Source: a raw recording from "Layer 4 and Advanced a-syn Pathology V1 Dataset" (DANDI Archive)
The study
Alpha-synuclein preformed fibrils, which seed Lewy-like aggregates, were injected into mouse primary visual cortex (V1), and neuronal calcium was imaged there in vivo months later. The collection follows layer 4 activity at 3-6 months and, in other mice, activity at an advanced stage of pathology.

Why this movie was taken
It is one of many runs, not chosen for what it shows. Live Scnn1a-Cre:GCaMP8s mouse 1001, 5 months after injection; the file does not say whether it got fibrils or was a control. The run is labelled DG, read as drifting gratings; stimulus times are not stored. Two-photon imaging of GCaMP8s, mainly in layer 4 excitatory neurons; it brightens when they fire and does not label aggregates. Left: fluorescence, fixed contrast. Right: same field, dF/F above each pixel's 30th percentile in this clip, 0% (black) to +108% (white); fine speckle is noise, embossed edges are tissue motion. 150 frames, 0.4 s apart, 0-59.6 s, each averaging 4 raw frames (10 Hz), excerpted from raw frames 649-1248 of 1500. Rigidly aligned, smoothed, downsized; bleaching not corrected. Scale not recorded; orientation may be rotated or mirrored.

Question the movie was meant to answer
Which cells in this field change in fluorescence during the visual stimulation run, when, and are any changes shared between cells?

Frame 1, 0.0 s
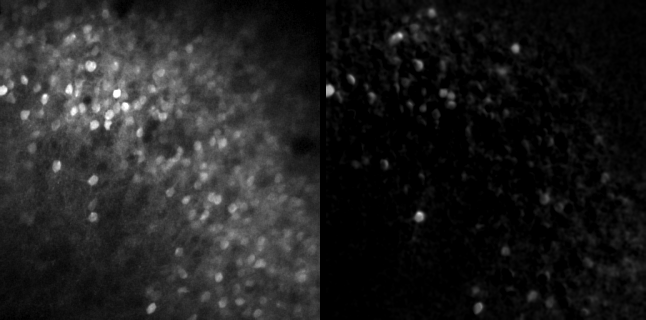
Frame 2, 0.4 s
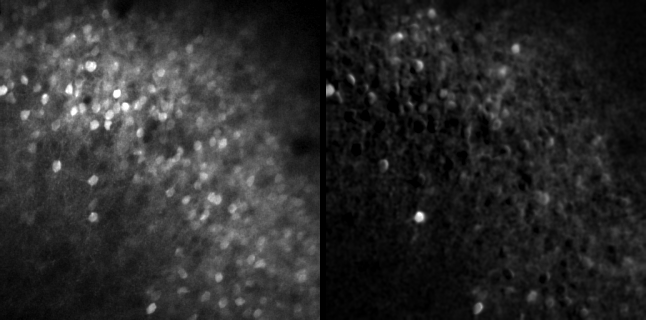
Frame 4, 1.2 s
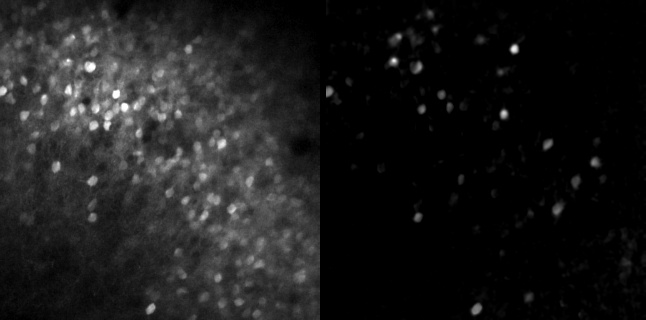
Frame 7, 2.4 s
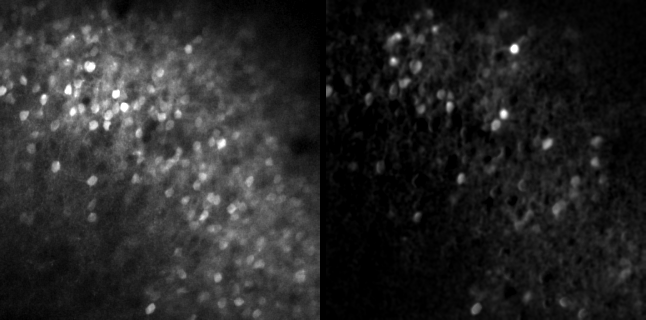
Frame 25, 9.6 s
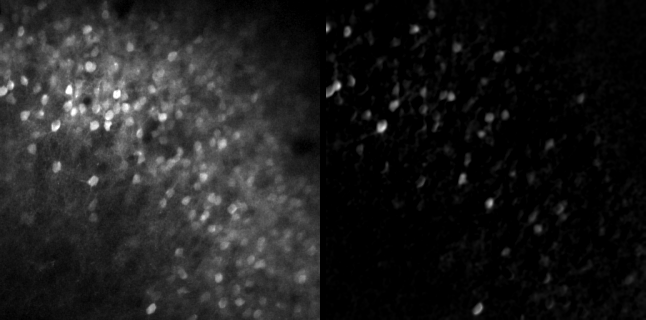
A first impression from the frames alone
One isolated neuron flares briefly at times that all fall near a 4 s grid. Seen: the same soma is bright near 0.4, 12.4, 20.0-20.4, 32.0, 44.0 and 52.4 s, dim in most frames between, and each flare lasts about 1-2 s. The gaps are close to 12, 8, 12, 12 and 8 s, all multiples of about 4 s. Most flares coincide with a broad neuropil brightening (0.4, 12.4, 20.0, 32.0, 52.4 s). Inference: the cell may respond to a pseudo-random subset of gratings shown on a regular schedule of about 4 s, so it could serve as an internal clock for the missing stimulus times. The notes list the flares but not their spacing. Caveats: the grid was found after looking, there are only six events, weaker signals near 22-24 s and 47.6 s do not fit as well, and arousal could act on similar intervals.

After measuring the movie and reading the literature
Neurons keep two beats of one four-second clock
A lone neuron in mouse visual cortex flares only at times that fall on a regular 4-second grid, and 30 of the 162 other cells measured around it keep the same beat, in two groups half a cycle apart; the missing stimulus log is needed to say what on the screen drives each group.

The stimulus log is missing, so nothing here proves what the neurons follow, and one indirect test of the offset reading came out negative. What is seen is still firm.

The first reader noticed one isolated cell flaring at gaps that are multiples of 4 s. The pixels bear this out. After neuropil subtraction its main half-rises fall at 0.2, 12.0, 19.5, 31.9, 43.8 and 51.7 s, and three weaker ones at 15.4, 35.7 and 47.4 s lie near the same grid. The apparent misfit at 22-24 s is the tail of the 20 s flare. The best period is 3.98 s, p = 0.004 after the search over periods.

Because the grid was seen first and tested second, other cells decide. Thirty-one of 163 cells, the target included, lock at 4 s; no other period away from it gives more than 5. A shuffle that keeps shared events gives at most 10. With the target removed the field still peaks at 4.00 s. Two other mice lock at 4 s in 109/240 and 86/276 cells; two further grating runs, one of them from this mouse, only weakly (4/197 and 4/164). The spontaneous run does not (1/205), although the target's waveform would have been found there in 75% of cells at 8x noise. That run does have 20 cells at 2.4 s, so bursts can imitate a rhythm, and it comes from another month and field. Motion, light leak, neuropil subtraction and frame averaging do not explain the 4 s beat.

The check also found something the reader did not. The locked cells here form two groups half a cycle apart, 13 early and 18 late, with the target in the early group. All 16 cells picked on the first half kept their phase in the second; the target missed that first-half threshold. In two other mice 107/109 and 78/86 locked cells are late. If screen and microscope start together, late would be the ordinary grating response, and the target would answer the grating's end or the blank's return. That is inference, little better than even. The opposite assignment, or two stimuli alternating every 2 s, remains open.

As a clock, the single cell is a modest guide and the population a better one, but not in every run.

Groups of opposed timing are known in mouse visual cortex; the nearest paper opened, PMC11015011, describes them in layer 2/3 with known stimulus times. What is left as new is one field where 13 of 31 locked cells hold the opposite phase. No source paper was found. Nothing here bears on alpha-synuclein, since injection is not stated. The log, or all 1500 frames, would settle onset versus offset.

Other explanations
1. Chance grid found after looking: 31/163 cells, 16/16 split-half and two other mice speak against it; <2%.
2. Arousal or movement: image motion shows no 4 s power (0.28, white = 1); the same exact period in other mice is unlikely; but no running or pupil record exists. About 4% as cause of the grid; may scale individual flares.
3. Screen-light leak: 4 s modulation scales with baseline brightness (1.5-2.8%), and the target rises over 100%; <3%.
4. Neuropil over-subtraction making the opposite group: split is present without subtraction; <3%.
5. Projection, averaging or excerpting: this is one plane, not a projection. Averaging 4 raw frames (0.4 s) makes 4 s exactly 10 frames, and could alias fast signals, but it would also damp them strongly and cannot make 1-2 s flares over 100% in one cell; the identically processed spontaneous clip gives 1/205. The 30th-percentile display baseline was not used for traces. Excerpting 60 of 150 s leaves 15 cycles and could mislead about selectivity; <2% for the grid.
6. Early group onset-driven and late group offset-driven, or two stimuli alternating every 2 s: not excluded; about 35-40%.
7. Alpha-synuclein pathology causes the second group: untestable, injection status not stated; <5%.

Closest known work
Nearest: PMC11015011 (opened, passages read). Awake mouse V1, drifting gratings, layer 2/3; activated 'onsemble' and inactivated 'offsemble' cells, and cells tied to interstimulus periods. Same: groups of opposed timing. Differs: layer 2/3, known stimulus times. Left as new: only that 13 of 31 locked cells in one mainly layer 4 field hold the opposite phase, and that the 4 s period can be read without a log.

PMC13496207 (opened, passages): stimulus-activated and stimulus-inhibited cells in visual and parietal cortex with repeated audiovisual stimuli; a secondary peak about 250 ms after offset. Differs: ramping cells, other stimuli; here the target rises sharply in some cycles.

PMC4537103 (opened, passages): late V1 rebound after brief grating flashes, and mention of the well-known OFF response. Differs: flashes, layer 2/3.

PMC6971207 (opened, passages): Scnn1a-Cre layer 4 imaging; tuning with 3 s gratings and 5 s gray. No offset group in passages read.

PMC7092962 (opened, passages): depth dependence of grating responses. No offset group in passages read.

PMC8643497 (opened, passages): cortical calcium imaging in an alpha-synuclein seeding model; no grating result in passages read.

PMC9072422 (abstract only, not opened): ON/OFF domains in mouse V1.

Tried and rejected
Pooled onset test at 4 s was weak in the main movie (R 0.16, below the null's 0.21; best period 2.0 s, R 0.42), and the coherent population sum gave p = 0.57 at 4 s. Two opposite groups cancel at 4 s and add at 2 s, which per-cell locking resolves.
The independent circular-shift null was dropped: it gave p = 0.002 at 4 s even for the spontaneous run. A block shuffle of all cells together replaced it.
A hint of cycle matching between groups for the target failed a permutation test.
Spatial segregation of the groups: none found (x p 0.12, y p 0.56).
Sensitivity: the added target waveform at 8x noise is recovered in 55-92% of cells across movies, 75% in the spontaneous run, so counts of locked cells are lower bounds.
Not run: 10 Hz onsets and all 1500 frames were not available.

